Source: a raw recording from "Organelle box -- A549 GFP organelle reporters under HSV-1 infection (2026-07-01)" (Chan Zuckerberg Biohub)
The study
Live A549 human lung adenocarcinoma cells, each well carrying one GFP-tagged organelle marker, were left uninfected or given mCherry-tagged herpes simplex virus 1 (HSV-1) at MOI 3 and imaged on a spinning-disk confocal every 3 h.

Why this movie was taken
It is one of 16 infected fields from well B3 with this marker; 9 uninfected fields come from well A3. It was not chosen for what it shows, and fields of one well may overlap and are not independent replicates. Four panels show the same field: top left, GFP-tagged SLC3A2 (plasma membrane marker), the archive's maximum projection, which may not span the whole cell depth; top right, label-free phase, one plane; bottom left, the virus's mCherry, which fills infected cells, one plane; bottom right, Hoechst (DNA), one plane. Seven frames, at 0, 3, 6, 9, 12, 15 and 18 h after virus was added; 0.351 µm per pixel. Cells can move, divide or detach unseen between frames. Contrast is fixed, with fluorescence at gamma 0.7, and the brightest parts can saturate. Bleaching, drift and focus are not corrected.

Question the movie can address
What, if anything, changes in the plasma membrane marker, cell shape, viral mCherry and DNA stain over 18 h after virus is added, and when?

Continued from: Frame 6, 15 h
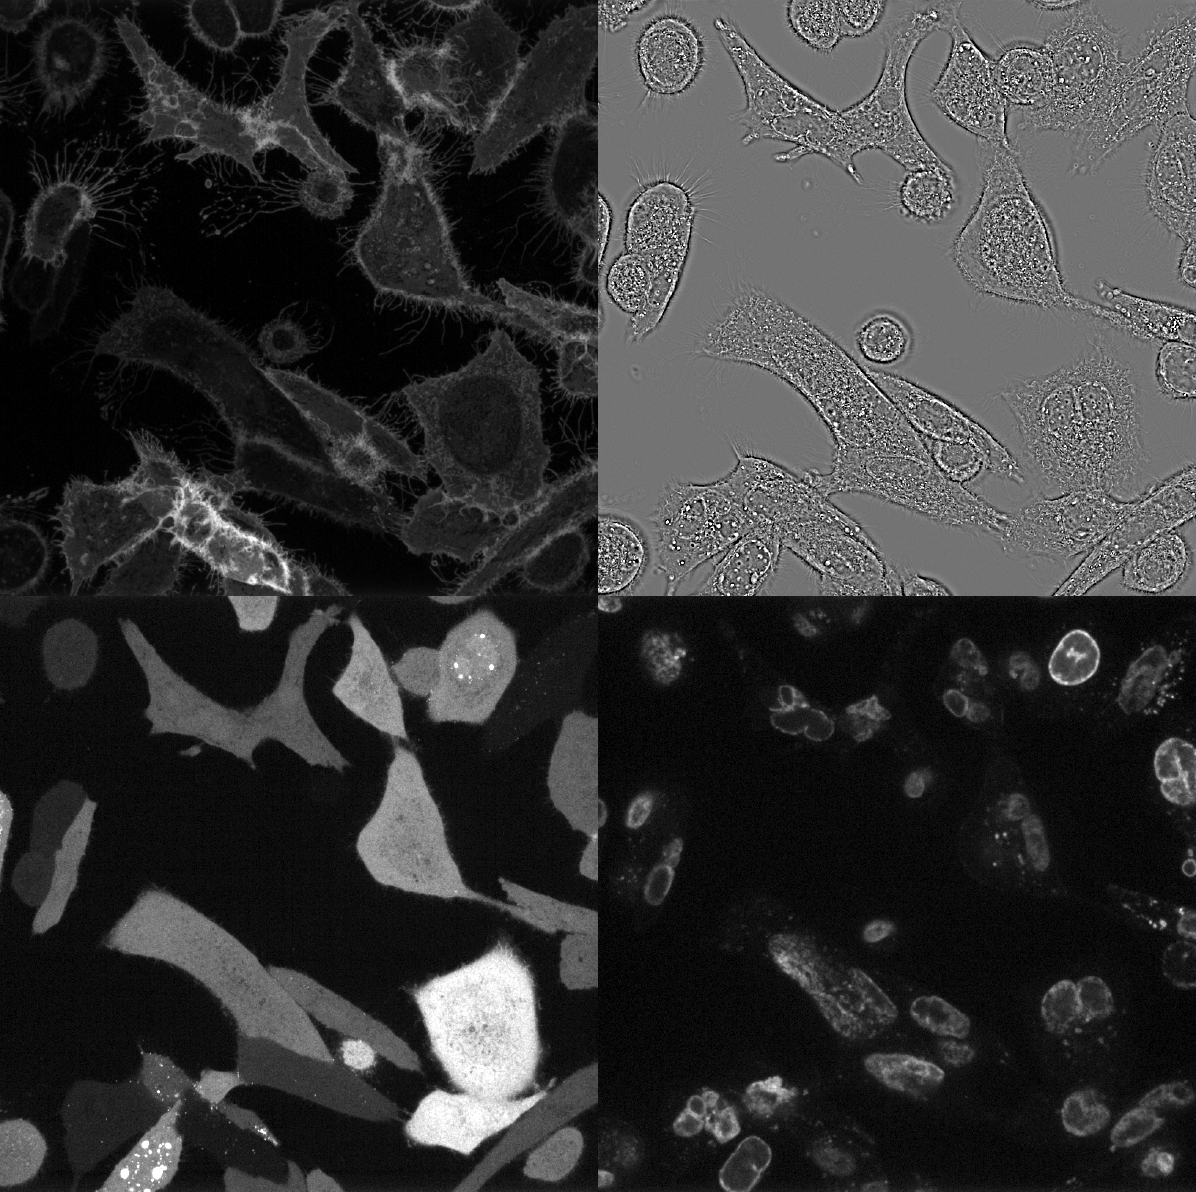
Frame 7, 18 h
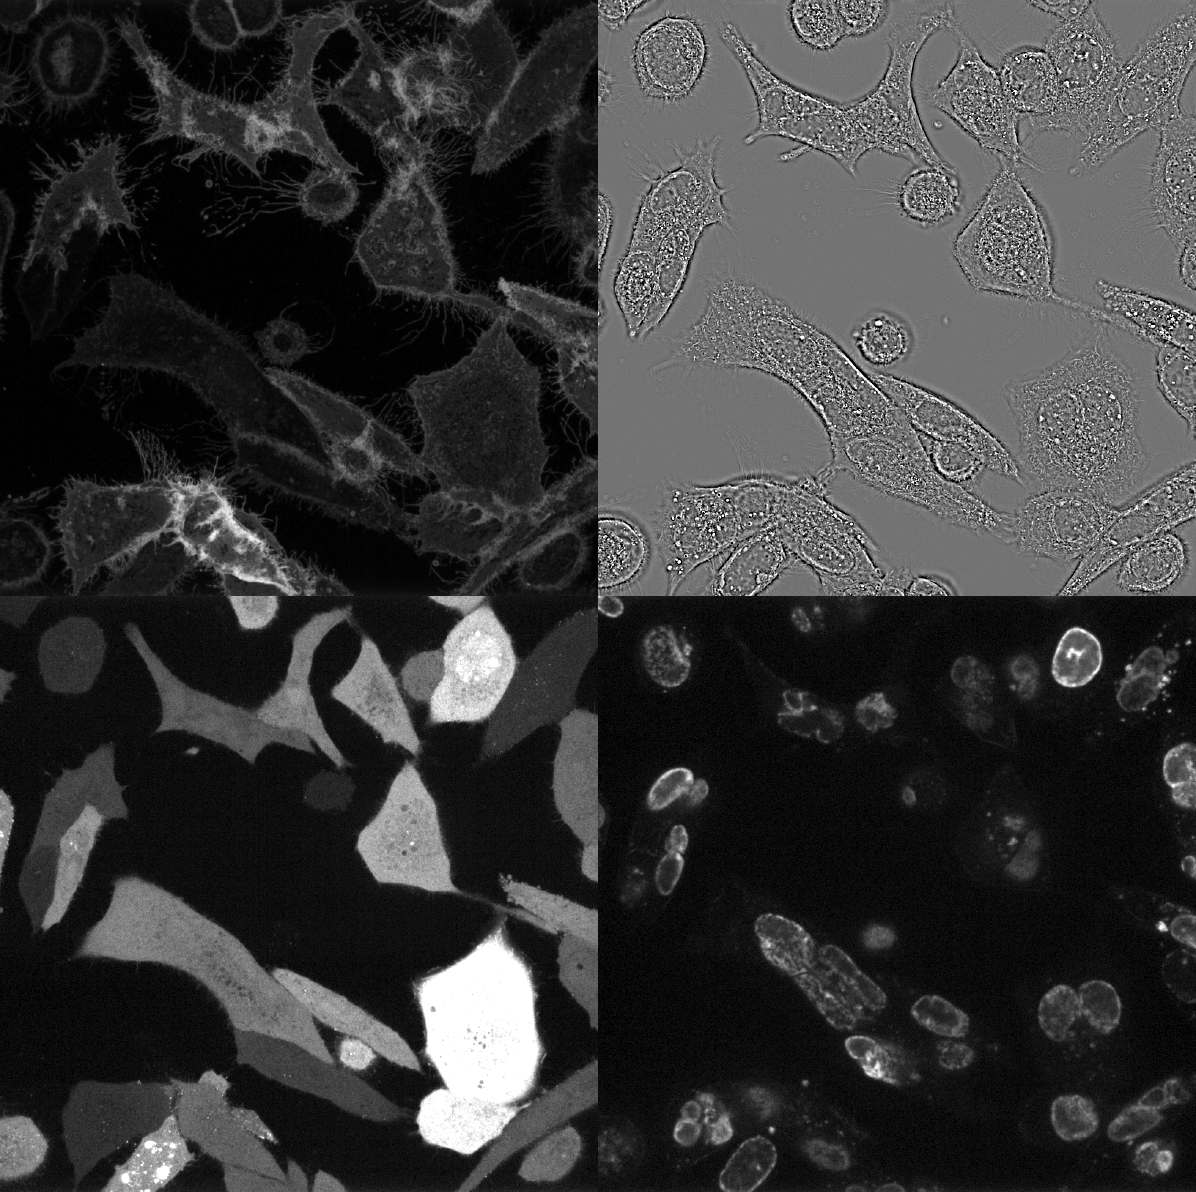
Late in this record, infection is still gaining ground in slow cells. The round cell below the forked upper-left pair and the long cell at the upper right, barely above background at 15 h, have brightened about five- and threefold in mCherry, while the broad lower-right cell has largely saturated. The round cell in the central gap shows only a trace, mainly small spots, without filling.

In the upper-left pair a sharp mCherry step is present again, now with the thin cell nearly twice as bright, which confirms that the two kept separate cytoplasm and their levels simply crossed. The left-hand three-nucleus body stays even, with three nuclear outlines now distinct, so fusion remains likely there. The large SLC3A2-rimmed compartments in the angular upper-left cell have mostly given way to dense ruffle-like patches, while smaller rings are clear in the right-hand fused body.

The bright upper-right cell now concentrates mCherry across much of its nucleus, inside a strong Hoechst rim with a residual central strand, perhaps around replication or assembly compartments. The former star cell has re-spread as mCherry rises, with a crisp Hoechst rim, so its rounding was reversible. SLC3A2 still marks cell edges, but its mean signal over cell-covered area is down about 45% from 0 h. Uninfected fields imaged on the same schedule show no comparable fall, so bleaching is an unlikely cause; reduced synthesis, surface removal or membrane lying outside the projected depth could each contribute.

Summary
HSV-1 delivers its genome to the nucleus, replicates there and turns the cell toward viral protein production. At 0 and 3 h the A549 cells were mostly flat, with SLC3A2 on edges, contacts and fine processes and no mCherry above background. By 6 h many cells had pulled in, leaving dense SLC3A2-positive fringes, probably retraction fibres; only a few showed faint mCherry. By 9 h mCherry filled about two-fifths of the cell area, unevenly, several nuclei had hollowed interiors with Hoechst-stained rims, consistent with replication compartments displacing host chromatin, and cells beside the gap had probably fused. From 12 to 18 h mCherry rose further, saturating most of the broad binucleate cell at lower right, while other cells became positive only late. Cell-to-cell differences could reflect entry time, genomes received or expression rate. The response was not uniform collapse: some bright cells stayed spread, and one retracted cell re-spread by 18 h. The round cell in the gap gained only a trace of mCherry.

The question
Largely yes. Shape changes first across the field, at 6 h, while most cells lack visible mCherry: cell cover falls from 85% at 3 h to 74% at 6 h and 59% at 18 h. In three uninfected fields it rises throughout, to 92–100%, with mitoses and no mCherry. Viral mCherry is faint at 6 h, widespread at 9 h, and covers about 67%, 84% and 89% of cell area at 12, 15 and 18 h. Hoechst shows clear rims in several nuclei from 9 h and in more later, whereas uninfected nuclei keep textured interiors; overall Hoechst dimming also occurs without virus and is not diagnostic. SLC3A2 moves onto fringes from 6 h and persists at surfaces to 18 h, but its mean over cell-covered area falls about 45%, and by more in two other infected fields, while the uninfected fields show no comparable fall. Bleaching is therefore an unlikely cause, though loss of protein cannot be separated from membrane outside the projected depth. The controls tie these changes to the infected well; fields of one well per condition are not independent replicates, so a well effect is not excluded.

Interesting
1. Retraction may be separable from strong viral expression. The star-shaped cell at upper left retracted by 9 h without visible mCherry, then re-spread as mCherry rose by 18 h. Uninfected fields did not retract, so virus exposure is the likely trigger, but virion components, early viral genes and stress are not distinguished. Confidence in the sequence is moderate. Compare UV-inactivated virus, with frequent imaging of an adhesion marker.

2. The body to the right of the gap is the best candidate for a virus-induced syncytium: three separately outlined cells at 6 h became one outline with three nuclei and even mCherry by 9 h. The long body to the left of the gap is a second candidate, with about three nuclei and a sharp mCherry step from the cell below. The forked upper-left pair is not one, since its levels crossed while a step returned. Confidence is moderate, since merging itself was unseen. Mix cells with two cytosolic dyes, block gB or gD, and photobleach one end.

3. The bright upper-right cell rose about tenfold in mCherry between 12 and 15 h, with nuclear foci at 15 h and a larger nuclear mass at 18 h, inside a Hoechst rim. This could be reporter trapped in replication or assembly compartments, or aggregation. Localisation is fairly secure; identity is not. Stain for ICP8 and capsid protein, and inhibit viral DNA replication.

